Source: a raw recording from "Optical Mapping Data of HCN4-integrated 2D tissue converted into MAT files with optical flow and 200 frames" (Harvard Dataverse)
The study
A data deposit of 25 high-speed optical mapping recordings of cultured 2D cardiac tissue described as HCN4-integrated (HCN4 is a pacemaker channel), supplied with computed optical flow, which is not shown here. The project README lists neonatal rat ventricular cardiomyocytes and calcium imaging; both are inferred to apply.

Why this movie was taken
It is one of the collection, not chosen for its content. Movies sharing file-name code 1 (undocumented; perhaps dish or camera position) are probably mostly repeats of one tissue. Single panel; grey is the authors' normalised signal, brighter meaning higher intracellular calcium (inferred). It shows change over time, not anatomy or single cells. Dark grey can be resting tissue or no tissue. Baseline was apparently removed by a temporal high-pass filter, so darkening below baseline after a bright phase, and slow recovery from it, can be artefacts. A 3 x 3 pixel spatial filter is listed. The 300 frames are each the mean of two stored frames (201-800 of 4,000); 164 x 164 px enlarged 2x; fixed contrast -0.4 to 1.0. Unknown: frame rate, scale, indicator, HCN4 cell location, and any pacing or drug.

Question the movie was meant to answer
None is stated; one can ask where and when the calcium signal changes across the field, and whether any pattern repeats.

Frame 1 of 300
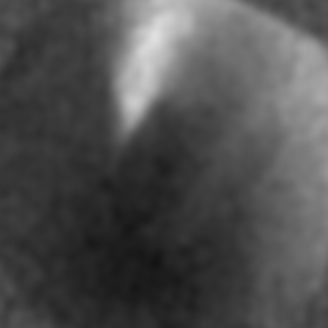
This is a cultured sheet of heart muscle cells, probably neonatal rat ventricular myocytes, that behaves as one excitable medium. In such sheets an action potential passes between cells through gap junctions. In each cell it opens L-type calcium channels, the entering calcium triggers release from the sarcoplasmic reticulum, and SERCA and the sodium-calcium exchanger then clear it, so calcium marks where excitation has just passed. HCN4 carries the inward "funny" current that depolarises pacemaker cells between beats. The recording can show where calcium waves start, how they travel and whether they repeat, but not which cells carry HCN4.

The sheet is already mid-activity. Calcium is highest in a tapering band of cells that narrows to a tip inside the field, while cells on the far side of the sheet hold intermediate calcium, probably part-way through their decline. The band's abrupt outer flank and more graded inner flank suggest a front advancing into the quiet cells beside it, though one frame cannot give direction. A front that ends within tissue could be the free end of a re-entrant wave, or could simply have met refractory, poorly coupled or absent cells. The darkest central area may be recently active cells pushed below baseline by the filter. The sharp dark corner probably lies outside the responsive tissue.

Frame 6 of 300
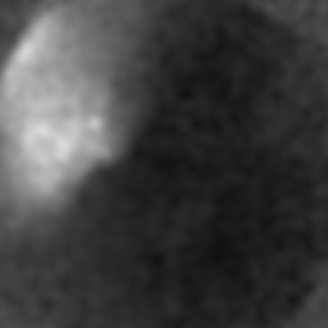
The excitation front has swept into the quiet cells beside the band, confirming the direction suggested earlier, and is now bending around the band's inner tip. Calcium rises out to a curved limit, probably the sheet's edge, while the leading cells now extend past the tip along that side. The far side has meanwhile declined and is now darker than the unresponsive corners, which fits filter undershoot after a transient.

The front advances unevenly. Its outer part crosses the sheet quickly, but the tip barely shifts, and a notch of cells between them stays low before filling in. Those late cells may be incompletely recovered, with sodium channels still partly inactivated, or weakly coupled; strong front curvature near the tip could also slow them by spreading current over more resting neighbours. Turning about a slow-moving tip favours re-entry, but a wave skirting a line of block would look similar, and no full circuit has yet been seen.

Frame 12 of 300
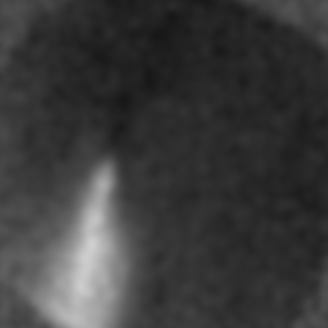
The excitation front keeps turning about its nearly fixed inner end, counterclockwise as viewed, and has reached cells along the lower edge of the sheet. Cells in the notch have filled in, leaving an almost straight front, so they were delayed rather than blocked. The outer end sweeps along the curved border, while cells close to the pivot are recruited only gradually. Late in the interval, the outer part of the front spreads noticeably into the next cells.

Behind it, the previously active cells have returned to low calcium, probably through SERCA uptake and sodium-calcium exchange, though the filter may exaggerate the drop. This leaves a wedge of high calcium, narrow at the pivot and broad at the edge, as expected if calcium transients last similarly long but propagation is slower near the centre.

This strengthens the case for re-entry, but a full circuit is still unseen, and the pivot could be functional or a small poorly excitable patch.

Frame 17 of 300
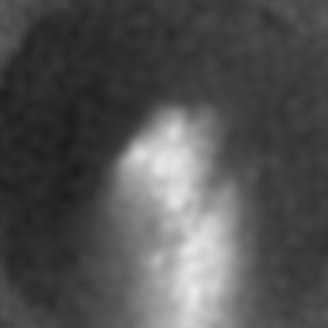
The excitation wave is still turning counterclockwise, but its inner end has left the pivot and is moving along a diagonal border. The end first held still while a finger of excitation pushed ahead; cells in the notch between them then activated, leaving a sharp, nearly straight edge with low-calcium cells beyond it. Those cells may be refractory from the previous pass or poorly coupled across that line. This corrects my nearly fixed pivot: the wave may instead be rounding an extended line of block, functional or structural, or its tip may be drifting.

The front has also become jagged. A second finger has formed nearer the lower border, with late cells between the two. Their similar slant suggests faster conduction along locally aligned cells, though patchy recovery could also produce it. Behind the front, calcium declines smoothly toward the side excited earlier, with one small cluster staying high slightly longer. The circuit remains incomplete.

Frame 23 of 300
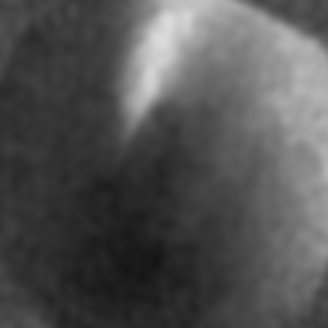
The excitation wave has rounded the far end of the diagonal border and now sweeps back through cells on its other side, which supports turning around an extended line of block over a simple pivot. Cells that stayed quiet beyond this line now carry high calcium, so they are excitable; they were probably refractory earlier, or the line itself couples poorly. A thin strip along the border held calcium while cells behind it declined, perhaps through late activation or slow crossing.

Elsewhere, the two fingers merged as the cells between them activated, and the broad outer front quickly reached the curved sheet edge, where it ended for lack of excitable tissue. Calcium there is now falling, with the earliest-excited central cells lowest.

The tapering band and declining far side closely resemble the opening arrangement, so the wave has nearly completed a circuit in about 22 frames. Re-entry is now likely; a second pass through the left side would confirm it.

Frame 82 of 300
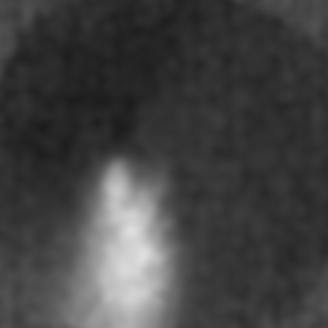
Re-entry is now confirmed: a single excitation wave keeps re-exciting the sheet counterclockwise. Within the latest lap it crosses the lower centre, sweeps the right side, rounds the top, passes through the left side and returns to its starting cells in just over 22 frames. The state at frame 23 recurs almost exactly at frame 68, about two laps later, so period and path are steady.

The details repeat too. The inner end splits into the same two fingers with late cells between them, and the same diagonal border forms. Each lap, cells on the part of this border nearest the pivot give two small calcium rises, one as each flank fires, perhaps partly through blurring. The flank beyond fires six to eleven frames late, in order from the border's far end back toward the pivot. The wave therefore rounds a line of block about a fifth of the field long. In an atrial myocyte line, cells within lines of functional block show similar double activity [PMC6004038]. Exact repetition makes random patchy recovery unlikely, but a stable functional line could repeat as well as weak coupling, fibre alignment or a scar-like gap.

Cells ahead of the front are at low calcium before re-excitation, which suggests time to recover, although calcium does not measure refractoriness directly. No separate focal source appears, so the rhythm needs no HCN4 pacemaking to sustain it.

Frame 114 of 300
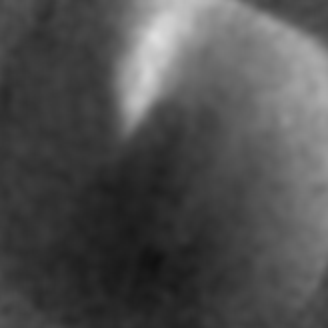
The same re-entrant wave still drives the sheet, with no visible change in rhythm or route. Over roughly one and a half more laps, each group of cells is re-excited in the same order. The pattern at frame 92 returns at frame 114, except that calcium on the right side has declined slightly less, so a lap still takes just over 22 frames. The calcium rise is similarly strong on these consecutive passes, with no clear sign of alternans, so sarcoplasmic reticulum refilling probably keeps pace with the rate.

The wave's inner end stays within one small left-of-centre region and the front straightens along the same diagonal. This steadiness fits anchoring to a structure, but a stable functional line of block would look the same.

A small lower-central cluster brightens most as the wave passes (frame 106), then falls lowest in the same place. These cells may release more calcium, but local indicator loading, normalisation and filter undershoot could exaggerate both swings.

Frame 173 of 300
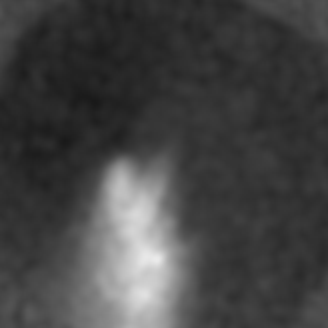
The same re-entrant wave persists, with no visible drift, breakup or competing source after more than two further laps. The arrangement at frame 114 returns almost unchanged at frame 159, two laps later, so the period is still just over 22 frames. The core is therefore stable, which either a fixed defect or a steady functional core could explain.

On the opposite side of the pivot from the line of block, cells again form a sharp slanted edge. Between frames 165 and 167 the front creeps through them at about a quarter of its typical speed while extending along the edge. It then pivots about its inner end, its outer part swinging through the lower sheet by frame 170. These cells each give a single transient per lap, so conduction here is slow rather than blocked. Such repeatable local delay fits weak coupling or unfavourable cell alignment.

Consecutive passes at frames 151 and 173 differ slightly in calcium, but the later front is less advanced, so this is not clear alternans. The same lower-central cluster still brightens most and falls lowest, pointing to a fixed property of those cells or their labelling.

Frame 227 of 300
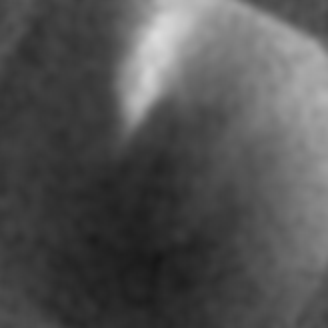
The same re-entrant wave has driven the sheet for more than two further laps, with no visible change in state. The pattern at frame 205 nearly returns at frame 227, with calcium on the right side slightly less declined, so a lap still takes just over 22 frames. Its inner end remains in the same small region, and no competing source or clear alternans appears.

These laps show that the two slanted edges behave differently. Below the pivot, the front forms a sharp, straight edge (frames 211 to 213) but keeps creeping across it. Above the pivot, the front faces the opposite way and stops: the near flank fires at about frames 194 to 197, the flank beyond only at about 203 to 208, in order back toward the pivot. That flank is re-excited around the end of the line rather than through most of it. The same edge re-forms at frame 224. Both edges lie roughly on one line, and away from the core the front travels about twice as fast along this general slant as across it. Cells aligned along this axis could explain the slow edge and favour block beside it, though alignment is not visible and a line of weak coupling would also fit. The lower-central cluster peaks again at frame 219.

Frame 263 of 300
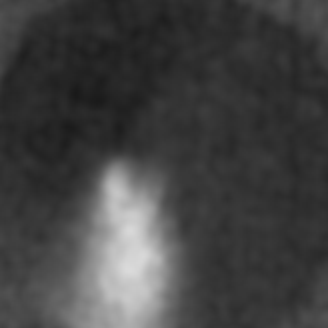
The same re-entrant wave has driven the sheet for a little over one and a half more laps, with no drift, breakup or second source. Frames 227 and 249 nearly match, as do 241 and 263, with the later front slightly behind each time, so a lap still takes just over 22 frames. The lower-central cluster is less bright at 263 than at 241 probably because the front has only just reached it, so this is not evidence of alternans.

Within the lap, the band of high-calcium cells is narrow above the core (frame 249) and again below it (frame 260), but broad as the wave sweeps the right and left sides (247, 255). If transients last similarly long everywhere, narrow bands mean slower conduction. Both fall where the front lies roughly along the slanted line, which fits slow conduction across aligned or weakly coupled cells, although front curvature near the core could add to the delay.

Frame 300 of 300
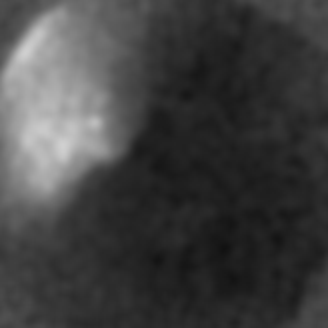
The same re-entrant wave drives the sheet to the end of the recording, completing about thirteen laps with no visible drift, breakup or competing source. The front at frame 300 is slightly behind its position at 278, whereas at 286 it is slightly ahead of 263, so a lap takes between 22 and 23 frames.

Throughout this last lap the wave's inner end stays within one small region left of centre. Below it, the front forms the slanted edge at frame 281, then advances through the cells beyond by 283 and 286, so those cells conduct, but slowly. Above it, the front halts along the diagonal (frames 290 and 292), and cells just beyond fire only at about frames 294 to 297, after the wave has come round the end. The wave thus circles a short line of block that continues on its other side into slowly conducting tissue.

A tiny cluster above the core brightens at both 278 and 300, another fixed local property of cells or labelling. Thirteen steady laps show a stable core, but calcium in this recording alone cannot tell structural anchoring from a functional line of block, or reveal any HCN4 contribution.

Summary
This sheet of heart muscle cells, probably neonatal rat ventricular myocytes, acts as one excitable medium. Action potentials passing through gap junctions trigger calcium release in each cell, and the cells then clear that calcium before the next pass. Throughout the movie a single re-entrant wave turned counterclockwise around a short slanted line of block left of centre, re-exciting cells at the top, left, bottom and right in turn. It was already running at frame 1, had nearly completed a circuit by frame 23, and was confirmed as re-entry by frame 82. Cells in the lower centre activated 13 times, from about frame 14 to frame 285, evenly spaced at 22.6 frames. Frames 1 and 227, ten laps apart, nearly match. The front ended at the curved sheet edge, was blocked along the slanted line above the pivot, and crept across a slow zone below it. No drift, breakup, competing source or alternans appeared by frame 300. The wave's origin was not recorded.

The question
The movie clearly answers where and when calcium changes, in frames but not in seconds or millimetres. Calcium rises at the top (frames 1, 227), left (300), lower centre (82) and then centre-right (17), before returning to the top. This repeats with nearly constant timing and strength, although the high-pass filter makes slow trends and depths below baseline unreliable. Why it repeats is only partly answered: circulating excitation explains the rhythm without a pacemaker. A permanent inexcitable gap is unlikely, because in recording 1210, whose outline and fine texture match this sheet, most cells at this site give near-full single transients while the wave turns elsewhere. HCN4's role is not answered, because its location is unknown and there is no control or channel block.

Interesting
1. *A line of block beside a slow zone.* Above the pivot, one flank of the line fires six to eleven frames after the other, and cells on the line nearest the pivot give two small rises per lap. Below it, conduction continues at about a quarter of the typical speed (frames 165, 281). Away from the core, the wave travels about twice as fast along the general slant as across it. The block and delay are well supported. Aligned cells are a probable cause but are not visible. Pacing from several sides would test direction dependence; actinin and connexin-43 staining would show alignment and junctions.

2. *A core that stays put, but not for good.* The inner end keeps to one small region for about thirteen laps. In matching recordings 1221 and 1210 the wave turns the same way at 27.3 and 33.6 frames per lap, around slanted lines in shifted places. A functional line of block, placed by recovery and rate and guided by tissue direction, is therefore more likely than a scar, with moderate confidence; that these are one tissue is inferred. In an atrial myocyte line, re-entry restarted after arrest never returned to the same site [PMC6004038]. Voltage mapping during re-initiated re-entry would test this here.

3. *A cluster with large swings.* Cells in the lower centre brighten most and fall lowest in the lower sheet on every lap, and the same spot stands out in recordings 1210 and 1221, so it is a lasting local property. They could release more calcium, but indicator loading, normalisation and filtering could explain this, so confidence in a cellular cause is low. Unfiltered data, a ratiometric indicator and caffeine-released store calcium would distinguish these.

